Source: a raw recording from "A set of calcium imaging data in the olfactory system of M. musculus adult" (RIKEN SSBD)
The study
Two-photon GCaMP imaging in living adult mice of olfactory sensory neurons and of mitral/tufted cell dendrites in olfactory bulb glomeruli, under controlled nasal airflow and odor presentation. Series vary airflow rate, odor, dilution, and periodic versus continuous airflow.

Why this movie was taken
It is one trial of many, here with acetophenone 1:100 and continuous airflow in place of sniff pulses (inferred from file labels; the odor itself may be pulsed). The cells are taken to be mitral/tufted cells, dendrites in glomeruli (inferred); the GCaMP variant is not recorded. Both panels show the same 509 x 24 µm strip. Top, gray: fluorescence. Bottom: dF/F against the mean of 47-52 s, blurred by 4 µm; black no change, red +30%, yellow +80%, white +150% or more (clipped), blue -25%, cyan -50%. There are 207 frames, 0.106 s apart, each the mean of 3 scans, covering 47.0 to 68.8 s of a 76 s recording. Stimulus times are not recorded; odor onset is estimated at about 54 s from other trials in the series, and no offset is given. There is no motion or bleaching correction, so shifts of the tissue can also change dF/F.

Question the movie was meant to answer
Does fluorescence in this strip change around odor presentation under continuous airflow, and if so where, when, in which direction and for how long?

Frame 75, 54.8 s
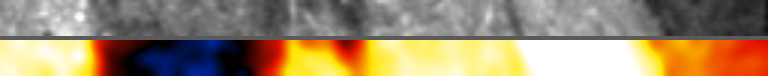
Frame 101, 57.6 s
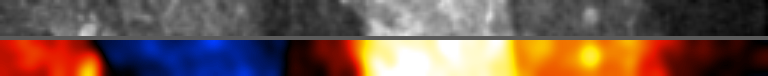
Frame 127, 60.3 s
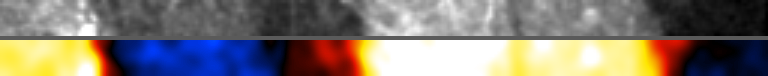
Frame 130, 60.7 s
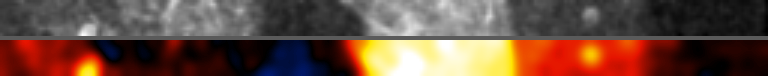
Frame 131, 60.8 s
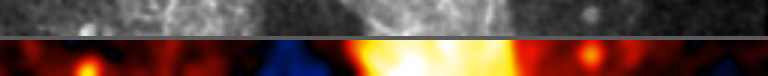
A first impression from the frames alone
Pulsed drive is converted into a plateau that does not step down when the bursts stop. Seen: neighbours cycle ten times and fall to baseline, while this glomerulus has progressively shallower troughs and stays above 125%. It passes the missing burst at 60.8 s without an abrupt fall and still holds about 80-100% at 68.8 s. Its early troughs show it can dim much faster, so indicator decay alone is too slow an explanation. Inference: a self-sustaining glomerular state, or high-affinity sensory axons responding to odor remaining in the nose. The dip below 80% at 68.2 s and recovery by 68.5 s imply renewed calcium entry, not passive decay.

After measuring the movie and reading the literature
One glomerulus stays lit after odor bursts end
In one recording, one of four odor-activated units in a strip of mouse olfactory bulb stayed bright and faded only slowly over eight seconds after a train of ten bursts ended, while the others went dark within about a second; the cause is untested.

The decisive tests cannot be run here: there is no presynaptic recording, valve record, flush, blocker or repeat. What follows concerns 1 of 4 activated glomeruli in 1 trial.

Acetophenone drives ten bursts at about 1.67 Hz between 54.6 and 60.5 s. What paces them is unrecorded; continuous airflow is inferred from a label. The left and right glomeruli follow every burst and then lose their signal with time constants of 0.19-0.25 s.

The glomerulus in question joins 1-2 frames later, peaks near 212%, drops to 90% between the first bursts, and fills in by about 58 s. When bursts stop, its cycle mean falls only about 10%. It then declines along a straight line from about 138% to 81% at 68.8 s. The retention is uniform: 33 of 33 blocks inside keep 77-89% of their signal just after the train and at least 51% after 67 s, against a median of -3% in 79 active blocks outside. Clipping, motion, saturation and repeated frames do not explain it. Averaging and blur could not create it, but the excerpt ends before the signal does.

The first reader's observation therefore stands, with corrections. 'Above 125%' holds only about 58-62 s, the troughs stop rising near 58 s, and other glomeruli undershoot or rebound. The 68.2 s dip is glomerulus-wide but belongs to a fluctuation near 1.1 Hz, so it does not show a restart.

The interpretation is weaker. The early fast fall argues that calcium is still entering (inference). But 'converted into a plateau' implies a special process, and a linear fast-plus-slow filter of the right neighbour's trace already gives rising troughs and a long tail. Its misfit is clear (rms about 22% against noise of 3.6%; too high late in the train, too large a fall at the end), so it is not a full account. The phasic and tail maps look alike, which gives no sign of a separate slow compartment.

I put slowly declining input, including odor washout, at 0.50, a self-sustained state at 0.25 and slow calcium handling at 0.18. The nearest paper opened, PMC8059884, reports slow glutamate tails after offset in some glomeruli; another opened paper reports mitral responses outlasting sensory input. Titles I could not open describe persistent mitral discharge and an odor afterimage. What remains is a clear single example of a known kind. The source paper was not identified.

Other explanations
1. Self-sustained dendritic or glomerular state, 0.25. For: fills in by about 58 s, loses only about 10% when pulses stop; PMC6597857 infers an extra source of drive where mitral responses outlast sensory input. Against: no held level, steady run-down, no switch.
2. Slow accumulation and clearance (buffering or a slow compartment) driven by the ordinary pulses, 0.18, raised by the new test. For: a purely linear fast-plus-slow (18 s) filter of R reproduces the filling-in and tail roughly: predicted 57, 99, 144, 170, 130, 108, 83% at 55.4, 57.2, 58.2, 60.0, 61.2, 64, 68.8 s against 90, 113, 142, 128, 138, 118, 81%. So no conversion or switch is needed for the general shape. A cell-like spot in R also decays more slowly than its neuropil. Against: rms error is 22-30% against baseline SD 3.6%, it overshoots late in the train, and it predicts a larger fall at the end than seen. Early-phasic and tail maps correlate 0.69-0.72, as well as the two phasic maps with each other (0.69), so no separate slow compartment is visible. The filter could equally describe slow input.
3. Odor still flowing at full strength, 0.04. Against: the other three activated glomeruli stop together and the suppressed one recovers.
4. Motion, focus, display or excerpting, 0.03. Against: checks.
The dip as proof of a restart: not supported as a distinct event.

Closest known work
Nearest paper opened: PMC8059884 (passages). Glutamate and calcium imaging at mitral/tufted dendrites; some glomerulus-odor pairs show prolonged increases returning slowly after offset; glutamate and calcium patterns agree (r about 0.87-0.90). Same: a glomerulus-specific slow tail. Differs, and all that is left as new: within one trial, pulse-following that fills in over about six cycles and then passes the end of the train with about 10% loss, beside neighbours that stop. I read passages, not the whole paper, so even this may be in it.
PMC6597857 (passages): mitral responses outlast sensory input after single artificial inhalations; shorter.
Matsumoto et al. 2009, 'Odor-induced persistent discharge of mitral cells in the mouse olfactory bulb': not opened, title seen; by title the same kind of phenomenon.
PMC3761593, Patterson et al. 2013, 'odor afterimage': could not be opened; title only.
PMC6772924, Carlson et al. 2000, long-lasting mitral depolarizations: could not be opened; title only.
PMC5890244 (passages): acetophenone activates the M72 glomerulus; the identity of ours is unknown.
PMC3578271 (passages): juxtaglomerular OFF cells rise at offset, unlike this continuous signal.

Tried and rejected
Clipping as the source of the plateau: removed by calibration, plateau remains. Motion: neighbour at most 0.1 px; an apparent 0.8 px shift inside the late glomerulus compares a dim with a lit image (r 0.69) and is not seen next door. Averaging of 3 scans per frame (0.106 s) limits the onset lag but cannot make an 8 s tail; the 4 µm blur can spread signal only at the edge; the narrow strip and the 47-68.8 s excerpt of 76 s hide anything outside, including how the tail ends. Detector offset is not subtracted, so true dF/F may be larger; comparisons within the ROI are unaffected. Common gain change: correlation with other ROIs after the train 0.05-0.29. Continued pulse-locked drive: amplitude at 1.68 Hz 2.3 against 15 at 1.12 Hz. Linear filtering of L: worse than R (rms 24-33).

